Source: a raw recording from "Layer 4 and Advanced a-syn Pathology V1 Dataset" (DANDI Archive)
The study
Alpha-synuclein preformed fibrils, which seed Lewy-like aggregates, were injected into mouse primary visual cortex (V1), and neuronal calcium was imaged there in vivo: in layer 4 at 3-6 months after injection, and in other mice at an advanced stage of pathology.

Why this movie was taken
It is one of many runs, visual or spontaneous, collected to follow V1 activity, and was not chosen for what it shows. Live Scnn1a-Cre:GCaMP8s mouse 1238, 5 months after injection; the file does not say whether it got fibrils or was a control. The run is labelled DG, read as drifting gratings; stimulus times are not stored. Two-photon GCaMP8s, targeted mainly to layer 4 excitatory neurons, brightens when they fire; it does not label aggregates. Left: fluorescence, fixed contrast. Right: same field, dF/F above each pixel's 30th percentile in this clip, black 0% to white +62%; speckle is noise, embossed edges are tissue motion. Clip 0-59.6 s, 150 frames, 0.4 s apart, each averaging 4 raw frames (10 Hz; raw frames 887-1486 of 1500), so brief events are blurred. Rigidly aligned, smoothed; bleaching uncorrected. Scale not recorded; the view may be rotated or mirrored.

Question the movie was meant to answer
Which cells, if any, change in calcium signal during the visual stimulation run, when, and are changes isolated or shared across the field?

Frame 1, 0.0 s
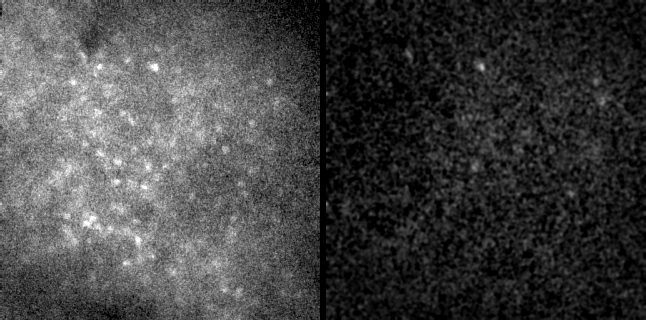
Layer 4 of mouse primary visual cortex is mostly quiet here, with only a few neurons carrying raised calcium. The small bright spots are probably cell bodies of Scnn1a-Cre excitatory neurons, and the haze between them is neuropil, the mingled dendrites and axons of many labelled cells, plus out-of-focus light. The dark notch at the upper edge is probably a blood vessel blocking light.

In mouse V1 generally, layer 4 neurons receive visual input from the thalamus, amplify it through local recurrent connections and pass it to the upper layers. Spikes open voltage-gated calcium channels, and calcium binding brightens GCaMP8s, so dF/F reports recent firing. Gratings should recruit cells according to their tuning and receptive fields, while running or arousal can shift many together. Alpha-synuclein aggregates could disturb this balance, but this mouse's treatment is unknown.

At this moment one bright soma in the upper part of the field stands clearly above its own baseline, with weaker candidates scattered elsewhere. The neuropil in the middle is slightly raised, perhaps a weak shared input. The bright cluster low in the field shows almost no dF/F, so its brightness probably reflects strong expression or steady resting calcium rather than a current burst.

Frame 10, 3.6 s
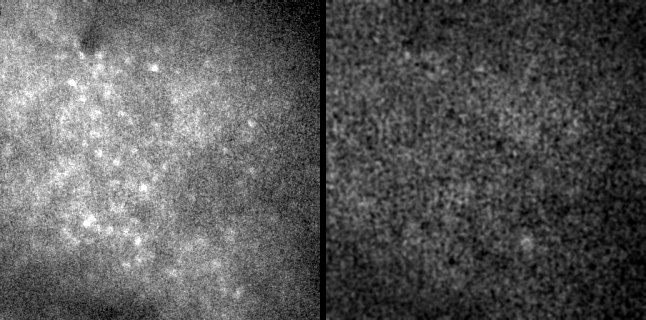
The layer 4 network moves from sparse firing in single cells to a shared rise in signal across much of the field. One neuron low in the field, well to the side of the bright cluster, rises from about 1.6 s, peaks near 2.4 s and has fallen to about half by 3.6 s, probably after a spike burst whose calcium is now being cleared. A right-hand soma brightens briefly at 1.6 s and another around 2.4-3.2 s, again at different times. The upper active soma is also weaker than at 0.0 s. A member of the bright cluster rises around 2.4-3.2 s, so that cluster is not purely static, as I first suggested.

The diffuse rise appears between 3.2 and 3.6 s, after a brief field-wide dip near 0.8 s. It is strongest in the neuropil and weaker toward the dim margins, which fits shared synaptic drive from a grating onset or arousal better than evenly added stray light. A small focus shift could also produce it, and because few somata stand out, widespread spiking is not shown.

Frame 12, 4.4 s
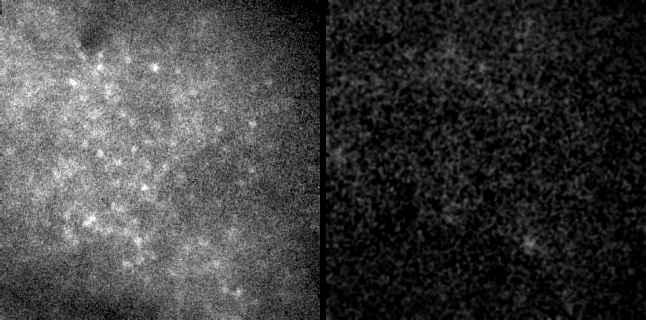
The shared signal in layer 4 collapses back toward baseline, leaving activity that again looks local. The neuropil is still raised at 4.0 s, and most of the drop comes by 4.4 s, so the shared rise lasted about a second or less. A brief volley of synaptic input followed by calcium clearance could produce this. However, some somata dim while others become clearer, and the pattern of resting cells changes more than usual across these frames, so brain movement through the focal plane probably contributes, which weakens the case for a purely neural rise.

The low-field source holds at about half its peak through both steps instead of fading further. jGCaMP8s fluorescence from a single spike halves in about 0.2 s in mouse brain [PMC10060165], so continued spiking would explain this, but its soft outline could also be an out-of-focus soma or a small dendritic patch. The upper active soma brightens modestly at 4.0 s and fades by 4.4 s, consistent with a few spikes.

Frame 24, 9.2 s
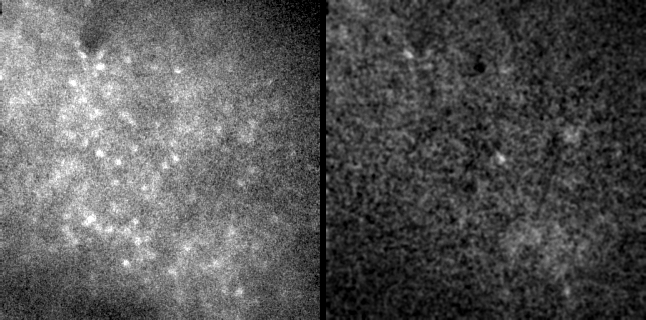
Layer 4 passes through a field-wide low at 5.2 s, then its diffuse signal climbs gradually to 9.2 s. A lull in shared synaptic input followed by rising network drive would produce this. However, the upper soma that was active at 0.0 s fades over several seconds and ends well below its own baseline, while other somata come into view. Falling calcium could contribute, but the exchange of visible cells fits slow tissue drift through the focal plane better, so I would not read the climb as network activation alone.

Some local changes may still be spiking. The source beside the vessel has been weakly raised since the clip began and strengthens from about 6.4 s to 8.8 s; so long a plateau could be sustained firing, but drift of the vessel edge could mimic it. A low-field soma near the margin brightens at 7.2 s. A soma near the centre brightens sharply at 9.2 s, after a weaker rise close by at 8.4 s, while low-field neuropil also rises. These differing times argue against one synchronous volley. The sustained low-field source has faded by 5.2 s, so its raised phase was finite.

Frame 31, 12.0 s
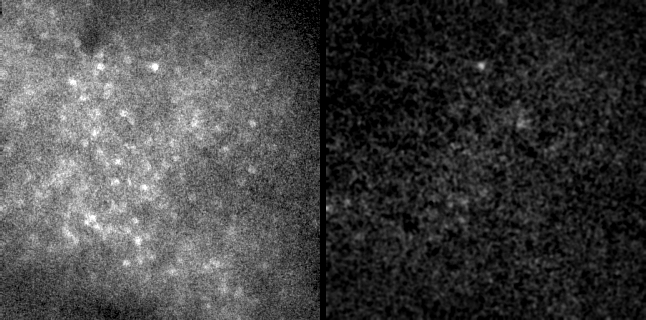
The upper soma regains its signal and then stays active while layer 4's shared signal falls around it. It was almost invisible at 9.2 s, is back near baseline by 9.6 s, strong from 10.0 to 11.2 s, and still raised at 12.0 s. Its return within 0.4 s, as low-field cells and neuropil fade, suggests that tissue moved back through the focal plane. That supports displacement as the cause of its earlier loss, though not always slow drift. Its continued rise above baseline probably adds real spiking.

Other candidates follow at different times: a second central soma, beside the one active at 9.2 s, brightens at 10.4 s and is gone by 11.6 s; a source near the lateral margin appears at 11.2 s; and a neuropil-like patch right of centre persists through 12.0 s. The diffuse signal peaks near 9.6 s and drops most by 12.0 s, so these staggered events look local, whether spiking or motion.

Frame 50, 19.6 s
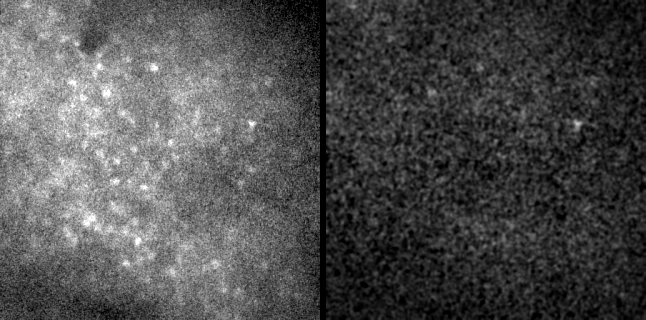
Layer 4's shared signal falls and recovers three times, while different neurons take turns standing above it. Diffuse dF/F is very low at 13.2 s, high by 14.4 s, very low again at 15.2 s, partly recovered at 16.0 s, lowest at 17.6 s, and raised at 18.4-19.6 s apart from a shallow dip at 18.8 s. Common synaptic drive, perhaps repeated gratings or changes in arousal, could produce this. The lows reach the dim margins, so changes in light transmission remain plausible, but the resting cells keep their relative brightness, which gives little support to focus shifts.

The upper soma stays above its surroundings through the 13.2 s and 15.2 s lows and until about 16.8 s, and has lost its signal by 17.6 s. That is far longer than one burst, so it probably kept firing. A soma right of centre joins at 14.4 s and peaks at 14.8 s as the field falls, with two low-field sources, and a source beside the bright cluster follows at 16.0-16.8 s. The patch right of centre seen at 12.0 s reappears at 18.4 s, so it was not continuously active. At 19.6 s, a soma farther right brightens most clearly. This turnover suggests sparse, asynchronous recruitment rather than one population burst.

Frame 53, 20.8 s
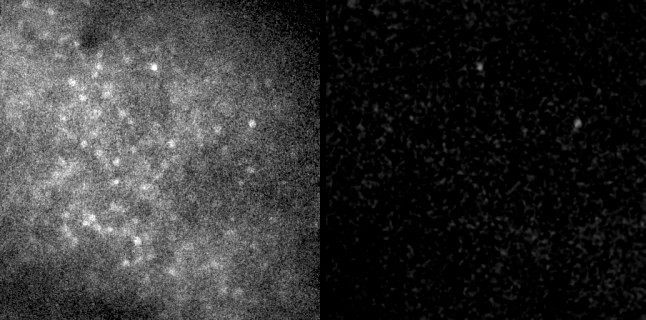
Two layer 4 neurons hold raised calcium while the shared signal around them collapses, so their activity is separable from the field-wide swings. The soma far to the right, already active at 19.6 s, is brightest at 20.4 s. The upper soma climbs from barely raised at 19.6 s to a peak around 20.0-20.4 s. Both remain above baseline at 20.8 s, when almost everything else is at its floor. Repeated spiking, with calcium entering faster than it is cleared, would produce this. Their overlap could reflect a common grating preference or shared input, but one episode cannot show that.

A central soma stands out only at 20.4 s and loses its dF/F by 20.8 s, perhaps after a brief burst.

The diffuse signal weakens by 20.4 s, then drops sharply within 0.4 s, even at the dim margins. The resting somata keep their pattern and contrast through this drop, so a focus shift is unlikely. Loss of synaptic drive to the neuropil fits better, although reduced light transmission cannot be excluded. Because each soma is seen through this haze, part of the fall in the active pair's dF/F belongs to the surround.

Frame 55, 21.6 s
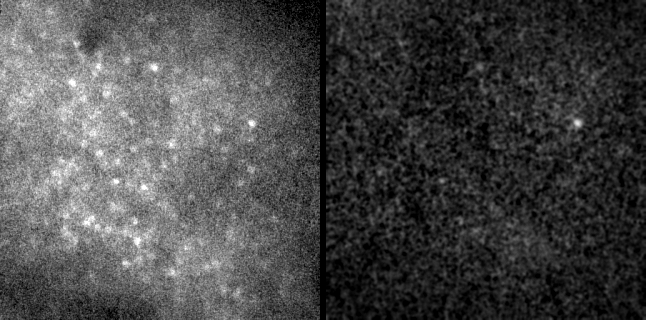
The far-right soma keeps firing while the upper soma weakens, so the two neurons active together at 20.8 s begin to part ways. The far-right cell stays bright at 21.2 s and is stronger at 21.6 s, about 2 s after it first stood out. jGCaMP8s signals from single spikes halve in about 0.2 s in mouse brain [PMC10060165], so repeated spiking is likely, perhaps driven by a preferred grating. The upper soma's signal above its surroundings falls by about a third even as the field brightens, so general dimming cannot explain its decline; calcium clearance as spiking slows is more likely, though it is still raised. This weakens the case for a lasting shared drive to the pair.

The diffuse signal climbs off its floor in two steps, showing first in low-field neuropil at 21.2 s, then nearly everywhere by 21.6 s. The resting cells show no change of pattern, so returning synaptic input to the neuropil is more likely than refocusing. The brighter surround adds to the far-right cell's last increase, but most of that cell's signal stands well above it.

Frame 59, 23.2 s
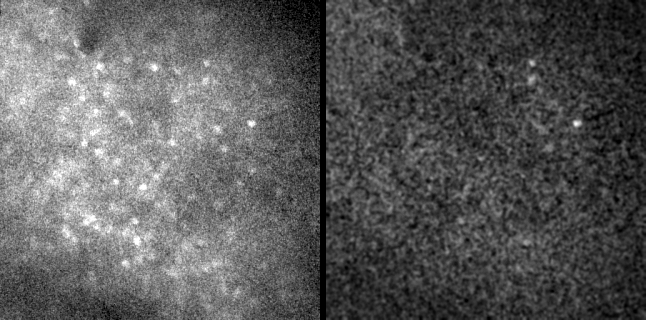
Layer 4 dips and recovers as a field, and a small group of neurons on its right side then stands out. The far-right soma falls to about half its signal at 22.0 s, stays there at 22.4 s and is strong again by 23.2 s. A pause in spiking followed by renewed firing would empty and refill it with calcium. The resting cells keep their pattern across this dip, so tissue displacement is not needed to explain it, and the cell never quite returns to baseline.

Two neighbouring sources above it, not evident at 21.6 s, appear in turn, one at 22.8 s and the second by 23.2 s. Shared grating-driven input could recruit them together with the far-right cell, although their onsets are staggered. The upper soma is only faintly above the brighter surround by 23.2 s, so it does not join this group.

The diffuse signal rises mainly between 22.4 and 22.8 s and then holds, even at the dim margins, which suits shared neuropil drive or a change in light transmission.

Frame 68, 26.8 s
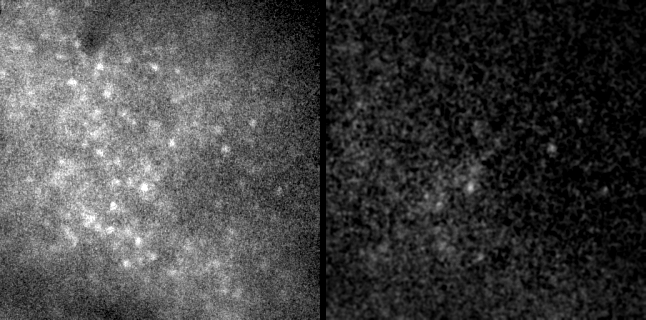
Layer 4's shared signal reaches its highest level so far at 23.6 s and stays high until 26.4 s, while activity passes from the right-hand group to neurons near the centre. The far-right soma and the lower of the two sources above it fade from 23.6 to 24.8 s; the upper one is already faint at 23.6 s. They probably stopped spiking and cleared calcium. A soma between that group and the centre brightens by 24.0 s and lingers weakly. Over 23.6-26.0 s the pattern of visible cells changes more than usual, so tissue displacement probably contributes to this exchange.

A central neuron is strongest at 25.6-26.4 s and still raised at 26.8 s, suggesting a spike burst or renewed firing. A patch beside it also stays raised, perhaps active neuropil or an out-of-focus neighbour. Two somata to the right appear at 26.4 s and persist.

The diffuse signal sags only slightly at 24.4-24.8 s, then falls sharply by 26.8 s, most on the right. The resting cells keep their pattern across that last fall, so loss of shared neuropil drive is more likely than displacement there.

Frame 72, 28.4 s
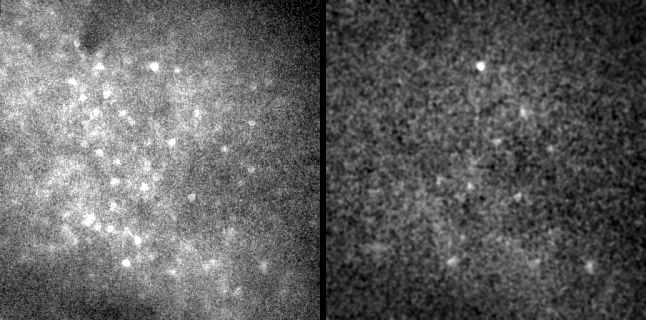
Firing in layer 4 passes from the central neuron to the upper soma, as the shared signal moves from a deep low to a broad rise. The central neuron stays above baseline through the 27.2 s floor and at 27.6 s, then has weakened by 28.0 s, which fits calcium clearance after its spiking slowed. The upper soma already stands out at 28.0 s, while its surroundings are still dim, and becomes the strongest source at 28.4 s. That head start and its contrast make renewed spiking more likely than field brightening alone.

The diffuse signal recovers only slightly by 28.0 s, then jumps within 0.4 s, even at the dim margins. At least five scattered somata emerge with it, on the right and low in the field, each well above its own surround. The other resting cells keep their pattern and contrast, and the vessel's shadow is no deeper or shallower, so refocusing explains this poorly. A grating onset or arousal recruiting several cells together with the neuropil is the better reading, and it makes this the clearest shared recruitment so far.

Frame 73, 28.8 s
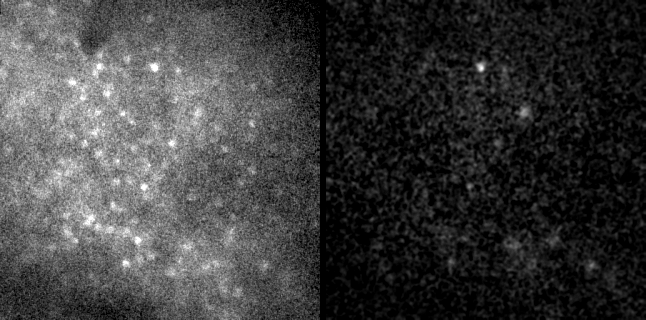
The shared rise in layer 4 collapses within 0.4 s, while the upper soma and several of the neurons recruited at 28.4 s stay above baseline. The upper soma is dimmer in total but stands out at least as far above its darker surround, so it is probably still spiking, and its signal does not depend on the field-wide brightening. The neighbour to its lower right also holds its dF/F, as does a soma low near the margin; a low-field soma holds it more weakly.

Other members of that group, including two right of centre, are back at baseline, probably after a spike or two whose calcium has already been cleared. Soft patches low in the field remain raised, perhaps neuropil or cells out of focus. The resting cells keep their pattern through the fall, so tissue displacement does not account for it. Loss of shared synaptic drive fits better: the neuropil drops first, cells with stronger firing keep their calcium, and weaker ones drop out. Dimming out to the margins still leaves a change in light transmission possible.

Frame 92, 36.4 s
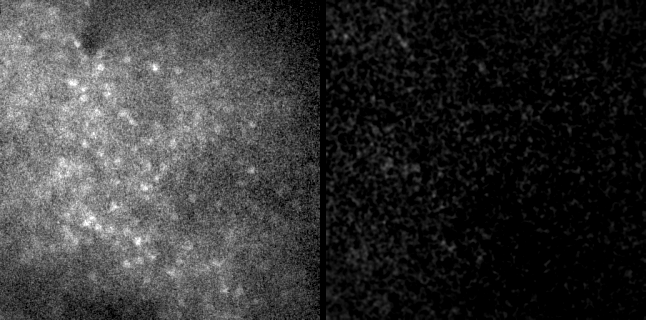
Layer 4 hands its clearest activity from the upper soma to a low-field neuron near the bright cluster, then back, while the shared signal keeps swinging. The upper soma outlasts the 29.6 s floor and is weak by 31.2 s. The low-field neuron builds from 30.4 s, is by far the strongest source at 31.2 s against only modest neuropil, and remains detectable at the next floor, 32.8 s. Its rise and two-second persistence suggest repeated spiking followed by calcium clearance rather than field-wide brightening.

The diffuse signal is broadly raised at 34.0 s, when the upper soma returns, and collapses by 34.4 s. The upper soma stays clear against that dark field until about 35.6 s, so its firing is again separable from the shared swing, and few other somata join.

By 36.4 s no neuron stands out firmly. The diffuse loss is deepest right of centre and low in the field, while the opposite side keeps weak signal. Uneven neuropil input could produce this, as could a slight tilt or shadowing of the tissue.

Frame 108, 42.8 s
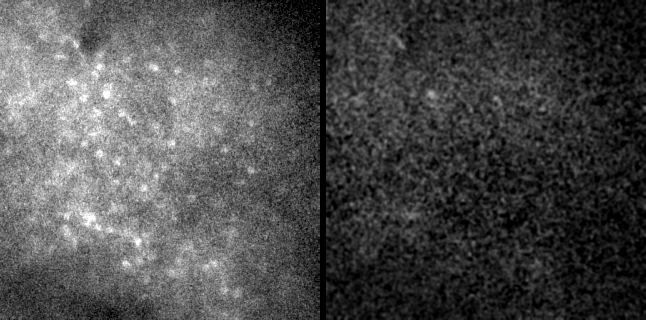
Layer 4 goes through its longest and deepest low so far and two broad rises, and firing that stands apart from these swings is confined to one or two neurons at a time. The diffuse signal nearly disappears from 36.8 to 38.4 s, although many somata remain visible in raw fluorescence, so that low is not simply a loss of cells from focus. Reduced synaptic drive or light transmission could both cause it. The rise seen at 39.6 s brings out no distinct soma, which argues against a strong population burst.

Two neurons then peak together at 40.4 s as the field falls: the lower of the two right-hand sources seen near 23 s, which is the brighter, and a soma just right of centre. Both are still visible at 40.8 s against a dim surround and weak by 41.6 s. Near-simultaneous spike bursts followed by calcium clearance fit best, perhaps with shared input.

By 42.8 s the shared signal is high again, mostly in the upper half, and a soma below the vessel brightens beyond its neighbours, probably through added spiking. The streak at the vessel edge and the modest rise in the low-field cluster are less certain, since the pattern of cells also shifts at this step.

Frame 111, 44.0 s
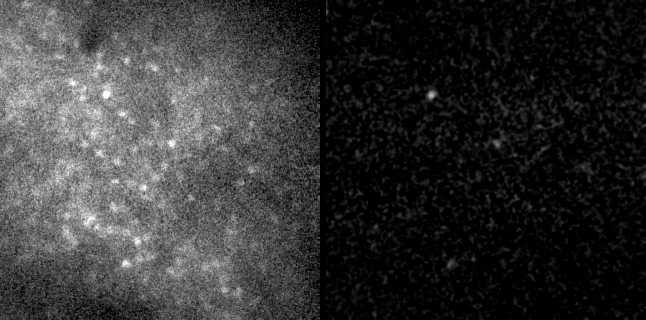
The layer 4 neuron below the vessel fires strongly and keeps its calcium raised while the shared signal collapses around it. Its dF/F jumps from modest at 42.8 s to the top of the display range at 43.2 s, while its neighbours barely change. Its total brightness is lower by 44.0 s, but its signal above the neuropil is as high then as at 43.2 s, so the apparent decline belongs to the surround. A rise within 0.4 s followed by a plateau fits spike-driven calcium entry renewed by further spikes, making it one of the clearest single-cell events so far and strengthening the spiking reading at 42.8 s.

A low-field soma appears weakly at 43.2 s and persists to 44.0 s, suggesting a smaller response with overlapping timing. A bright-cluster source stands out briefly at 43.2 s, so it is uncertain. A central soma becomes faintly visible by 44.0 s.

The diffuse signal falls in two steps to a low at 44.0 s. The resting cells keep their pattern through it, so lost shared drive, or less light reaching the detector, is more likely than displacement.

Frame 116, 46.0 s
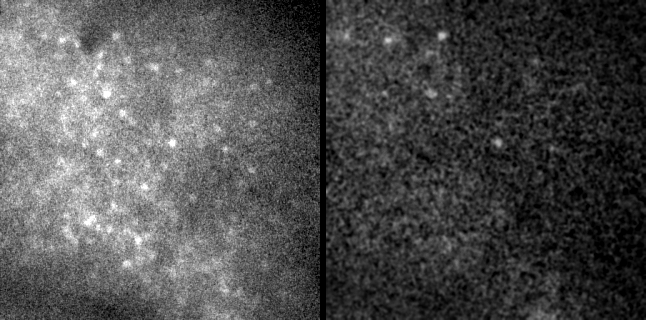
Two layer 4 neurons stay active through another collapse of the shared signal. The neuron below the vessel is still raised at 45.6 s, 2.4 s after it reached its brightest, and outlasts the deep 45.2 s floor. jGCaMP8s fluorescence from a single spike halves in about 0.2 s in mouse brain [PMC10060165], so spiking probably continued throughout. The central soma, faint at 44.0 s, brightens sharply at 44.8 s while its surroundings darken, then remains above baseline through 46.0 s, which favours real spiking. The low-field soma also reappears at 44.8 s. The two main cells overlap, but their peaks differ by over a second, so a single synchronous volley is unlikely.

By 46.0 s the diffuse signal jumps within 0.4 s and somata flanking the vessel appear. Shared drive could recruit them, but they also emerge in raw fluorescence, the neuron below the vessel softens, and the overall pattern of visible cells changes abruptly at this step, so tissue displacement probably contributes.

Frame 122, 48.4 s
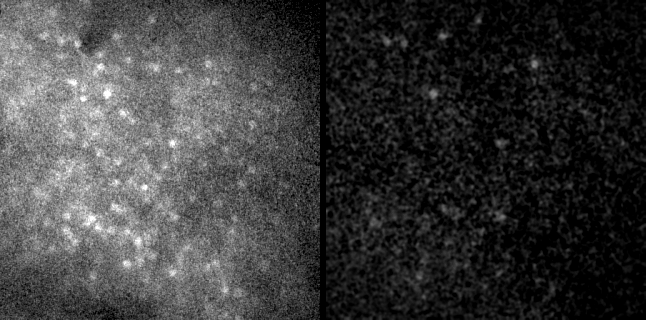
A third layer 4 neuron, in the upper right of the field, joins in as the central soma declines. It is the upper of the two right-hand sources seen near 23 s. It is barely detectable at 46.0 s, stands out by 46.4-46.8 s, peaks at 47.6 s and remains raised at 48.4 s. Its build-up over more than a second suggests repeated spiking, followed by calcium clearance. The two somata flanking the vessel, which came on together at 46.0 s, weaken gradually but stay detectable after their surroundings darken. That course allows real firing, but so abrupt a joint onset is also what a small displacement bringing both into focus would give.

The central soma dims by 47.2 s and is clearer at 48.0 s, while the neuron below the vessel fades at 46.4 s and is compact again by 47.2 s. Such gaps probably involve focus changes as well as firing.

The shared signal is strongest toward the upper left at 46.8 s, spreads more evenly by 47.2 s, then collapses in two steps to 48.4 s. Many somata remain sharp in raw fluorescence, so falling neuropil input is likely, although reduced light transmission remains an alternative.

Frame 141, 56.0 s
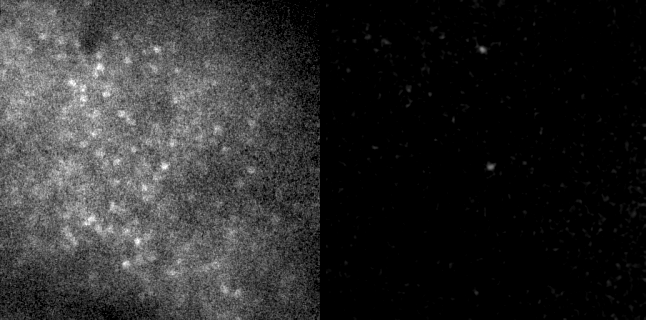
Layer 4's active set turns over almost completely across several field-wide cycles, with lows at 48.8, 50.0, 52.0 and 56.0 s and a shallower one at 54.4 s. By 49.6 s the upper-right soma and the neuron below the vessel have lost most of their dF/F against a brighter surround, probably as spiking eased and calcium was cleared; the latter remains sharp in raw fluorescence, so displacement alone is unlikely.

The somata flanking the vessel, raised since 46.0 s, brighten again at 50.8-51.2 s and are joined by one at its tip. All outlast the 52.0 s floor and weaken by 53.6 s. Renewed firing is possible, but a plateau of many seconds in cells hugging the vessel also fits slow drift of focus. The broad rise at 54.8 s brings out no clear soma, again arguing against a population burst.

Two separated neurons, one in the upper field just above the often-active upper soma and one near the centre, switch on together at 55.2 s, peak at 55.6 s as the field falls, and are still distinct against the collapsed signal at 56.0 s. Near-coincident spiking is likely, perhaps through shared grating drive, but the pattern of visible cells also shifts at 55.2 s and the old upper soma has sunk below its baseline, so refocusing may contribute.

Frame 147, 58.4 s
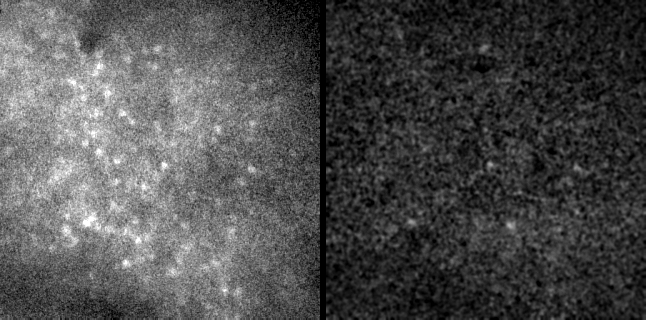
The central layer 4 neuron remains active through two more field-wide swings, although its calcium signal weakens overall. It stands out in every sample from 56.0 to 57.6 s, is barely detectable at the 58.0 s low, and is modestly raised at 58.4 s. Its persistence makes real spiking more likely than the refocusing I allowed for at 56.0 s; probably it fired repeatedly and is now clearing calcium. The upper-field neuron that came on with it follows a similar but weaker course, so the pair's overlap holds. However, both dip and recover with the surround, so the shared swing probably shapes part of this common timing.

The diffuse signal recovers by 57.2 s, falls by 58.0 s, then jumps everywhere within 0.4 s, even at the dim margins. Two low-field sources and a right-hand soma not seen active before emerge with it. Shared drive could recruit them. The dark patch just below the active upper-field neuron is the earlier upper soma, now well below its own baseline. It has been sinking for several seconds and probably has drifted out of focus, so slow displacement is present, but it does not explain a field-wide jump in 0.4 s.

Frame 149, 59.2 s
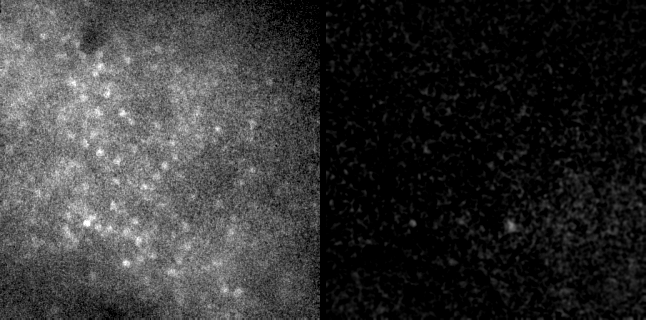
Two low-field layer 4 neurons, one of them among the brightest members of the cluster, keep raised calcium while the shared signal collapses around them. Both gain dF/F from 58.4 to 58.8 s as the neuropil darkens, then weaken by 59.2 s but remain the clearest sources. A rise against a falling surround makes overlapping spike bursts, followed by calcium clearance, more likely than field-wide recovery alone. They could share grating drive, but one episode cannot establish that; the right-hand cell's softer outline at 59.2 s may be a small focus change or its weaker signal.

The central neuron is still raised at 58.8 s and close to baseline by 59.2 s, ending its episode. The upper-field neuron and the right-hand soma that emerged at 58.4 s lose their dF/F by 58.8 s, so the latter's single-frame appearance is weak evidence of firing.

The diffuse signal falls in two steps, leaving a faint remnant only toward the lower right. The resting cells show no change of pattern at the main step, so uneven local neuropil input is somewhat more likely than tissue displacement.

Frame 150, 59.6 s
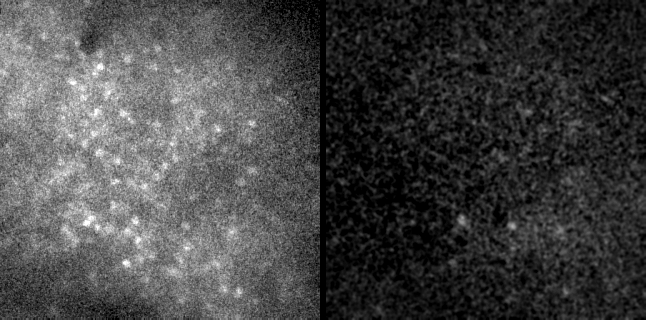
One low-field layer 4 neuron keeps its raised calcium as the shared signal begins to return, while its partner in the bright cluster falls back to baseline. The persisting cell stays in place and turns compact again. Its signal has now lasted through both the collapse and the partial recovery, which favours continued spiking, since jGCaMP8s itself decays within a fraction of a second. The pair's overlap was therefore brief, weakening the case for lasting shared drive.

A soma between those two emerges within 0.4 s, and a fainter source appears to the right. Spike bursts could produce both, though a single final frame cannot separate this from a small focus change. The diffuse recovery is weaker on the cluster's side, fitting uneven neuropil input or tilt.

Across the clip, the best-supported firing is sparse and staggered. The shared swings mostly leave the pattern of resting cells unchanged, which favours a neuropil signal over displacement, but without stimulus times no single swing can be assigned to a grating.

